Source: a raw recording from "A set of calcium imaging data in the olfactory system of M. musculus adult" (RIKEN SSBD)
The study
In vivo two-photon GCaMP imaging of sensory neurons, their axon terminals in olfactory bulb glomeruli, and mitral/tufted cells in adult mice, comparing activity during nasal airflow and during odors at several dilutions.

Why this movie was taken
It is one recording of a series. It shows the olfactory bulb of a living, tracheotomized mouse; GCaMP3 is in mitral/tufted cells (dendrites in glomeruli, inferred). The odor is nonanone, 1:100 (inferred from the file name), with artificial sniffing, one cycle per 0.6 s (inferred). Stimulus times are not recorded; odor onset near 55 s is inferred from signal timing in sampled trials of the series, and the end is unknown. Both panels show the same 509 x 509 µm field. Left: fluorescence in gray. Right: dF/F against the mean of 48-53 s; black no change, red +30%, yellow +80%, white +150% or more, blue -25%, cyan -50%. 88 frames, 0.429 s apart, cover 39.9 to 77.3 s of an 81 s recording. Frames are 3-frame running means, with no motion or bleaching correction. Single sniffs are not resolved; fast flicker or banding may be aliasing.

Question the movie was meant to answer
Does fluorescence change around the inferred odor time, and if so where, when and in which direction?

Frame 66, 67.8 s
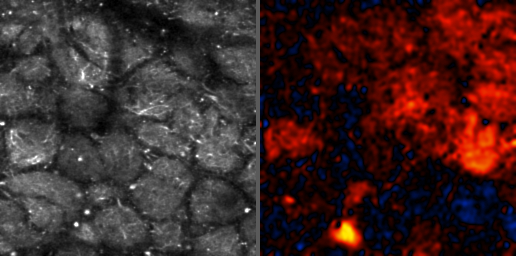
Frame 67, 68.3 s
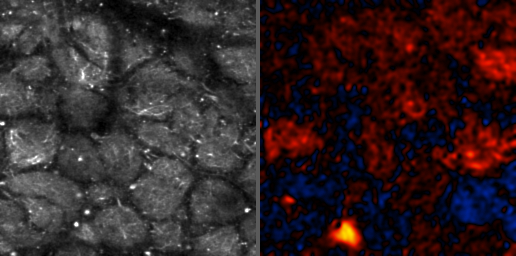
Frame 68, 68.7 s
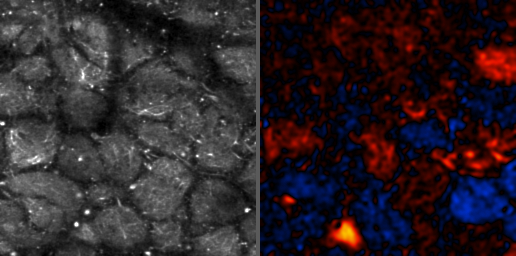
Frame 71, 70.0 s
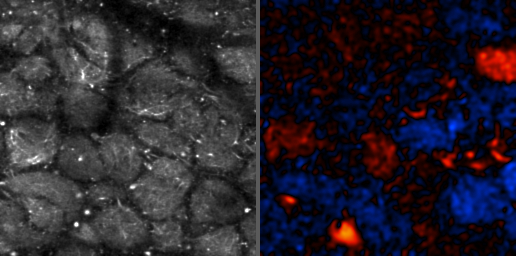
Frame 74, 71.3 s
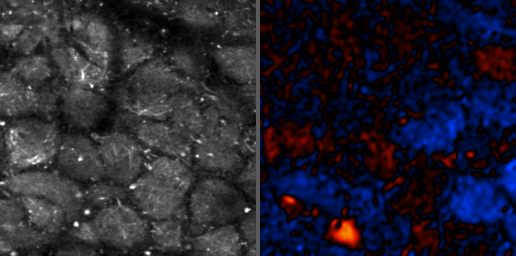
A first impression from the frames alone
Glomerulus almost silent during odor rises only as the response collapses. This unit stays close to reference during odor, then rises throughout its outline at 67.8-69.6 s to about +12% and fades slowly. Its partner does not show an equal rise. Filling a single outline favors a glomerular off-response over motion. Release from inhibition, offset-specific sensory input, or a change of airflow when the valve closes could each produce it.

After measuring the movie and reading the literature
A smell unit that lights up at odor's end
In a mouse's olfactory bulb, one round processing unit that hardly responds during about 12 seconds of odor brightens for a few seconds just as its neighbors' odor response collapses, and it does so in both recordings of the same spot, while the unit beside it stays quiet.

The tests that would fix the cause of this event, a blank valve, varied odor duration and imaging of the sensory terminals, cannot be run on these files. What can be tested is whether the event is real and selective.

The bulb's glomeruli each collect one receptor type, and here the indicator is inferred to lie in the dendrites of the output neurons. During nonanone many glomeruli brighten strongly. The inner member of a touching dim pair does not: after a small onset blip shared with its partner, it returns to its reference level. As the bright glomeruli collapse, near 68 s, it brightens by 17-19% (about 11% on the movie's own scale, where detector offset is left in), peaks within two seconds, then fades. The partner stays within about 2% of reference. The rise covers 99% of the pixels in the outline and ends at its borders.

This happens in 2 of 2 recordings of the field, which are not copies; the replicate is smaller and briefer, peaking at +12.8%. Motion predicts 0.1-0.4%, neighbor light should fall at this moment, and four baseline windows give the same answer. The three-frame averaging blurs timing but cannot make a rise of seconds in one outline. Among 10 ROIs outside the strong responders, 2 overshoot in both recordings, this unit clearly and a larger glomerulus weakly in one. The event is selective, not unique.

An OFF response is the best reading; that the responders' collapse marks odor end is inferred, as there is no stimulus record. The mechanism is untested. Rebound after inhibition fits a slight late-odor dip, but the overshoot is 4-8 times that dip, and one more deeply suppressed unit does not overshoot in either recording. Across the field, deeper suppression did not give more overshoot. Simple release back to rest is thus insufficient; rebound excitation or sensory drive at offset is needed. An airflow effect of valve closure is less likely, since valve opening gives no extra rise over the partner, but is not excluded.

OFF responses are established here. The nearest paper opened reports occasional mitral-cell OFF responses to long odors and none in nearly 1000 external-tufted-cell pairs. Others tally them in mitral and tufted cells and in juxtaglomerular neurons, where latency tracks odor duration and some inhibited cells rebound. In awake mice, sniff bursts at offset can imitate them; here artificial sniffing is inferred. What is left as new is one whole-glomerulus case beside a silent neighbor, in one field of one mouse. The source paper was not found, so whether it plots this unit is unknown.

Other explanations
1. Offset-specific sensory input (receptor suppression and rebound, or falling concentration crossing an effective range), about 30%. For: a whole outline fills, as expected if one receptor type drives it; the responders fall over about 2 s. Against: no extra rise of R over L at onset (-0.5 and -0.1 points), though the onset sweep is faster. Untested: no sensory-terminal signal.
2. Airflow or valve change at closure, about 15%. For: the study concerns airflow responses; no blank trial. Against: no extra rise of R over L at valve opening, and only 2 of 10 ROIs outside the strong responders overshoot in both recordings. Not excluded.
3. Spontaneous event, under 3%. Against: 2 of 2 recordings at the same time; peaks +19.5% and +12.8% against baseline maxima +3.0% and +4.2%.
4. Motion, focus or scattered light, under 3%. Against: motion predicts at most 0.1% and 0.4%, scattered light should fall at this time, and L is flat. Axial shift was not measured, but it would have to spare L.
5. Weak delayed ON response, under 5%. Against: flat for about 8 s, then rising only as responders fall. Varied duration would settle it.

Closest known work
Nearest: PMC4219419 (opened at matched passages). Two-photon calcium imaging in mouse olfactory bulb with 15 s odors; mitral cells 'occasionally showed off-responses', citing earlier work; none in almost 1000 external-tufted-cell odor pairs. Same: mouse, calcium, long odor, OFF signal in output neurons. Differs: cell populations, not a whole glomerular outline beside a silent neighbor; that is all that is left as new here.
PMC6662826 (opened at matched passages): tallies OFF responses in mitral and tufted cells and tests removal of EPL-interneuron GABA. Differs: cells, 4 s odors.
PMC3578271 (opened at matched passages): juxtaglomerular neurons with OFF responses whose latency tracks odor duration; 4 of 7 odor-inhibited neurons showed rebound firing. Differs: single juxtaglomerular cells.
PMC3610170 (opened at matched passages): GCaMP2 in M/T glomeruli; in awake mice odor offset can give apparent responses when sniff bursts occur. Here sniffing is artificial (inferred) and the rise is confined to few units.
PMC8127944 (opened at matched passages): M/T glomerular imaging; keeps 1 s after the plume because inhibition can cause rebound in tufted cells. No offset map of this kind in the passages read.
PMC8059884 (opened at matched passages): suppressed M/T calcium usually goes with suppressed glutamate input; a lead for sensory-input origin.

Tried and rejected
Rejected: motion (registration and motion-only simulation), scattered neighbor light (partner as local control), chance (baseline range and replicate), baseline choice and saturation, duplicated recording (frame-noise correlation -0.005). An early impression that only part of the outline fills was rejected by the step profile and quadrants: the 'right edge' ROI crossed the border of a falling neighbor.
Went against my reading: no support for deeper suppression giving more overshoot; over suppressed windows, less suppressed ones ended higher in the main movie (rho 0.56, p=0.01, n=19), with no clear link in the replicate (rho 0.28, p=0.29, n=16). The replicate rise is smaller and its baseline noisier. The second unit's mean rise in the main movie (+3.6%) is within its baseline range; only its peak exceeds it.
Withdrawn: I had used x=225, y=200 as a deeply suppressed unit without overshoot. It first responds at +59 and +72%, and late in the replicate's odor is only -1.8%, so it is no clean test.
Excluded by eye from the 10-ROI count as an OFF unit: x=165, y=225, high after offset but also late in odor and very variable at baseline (SD about 6%).

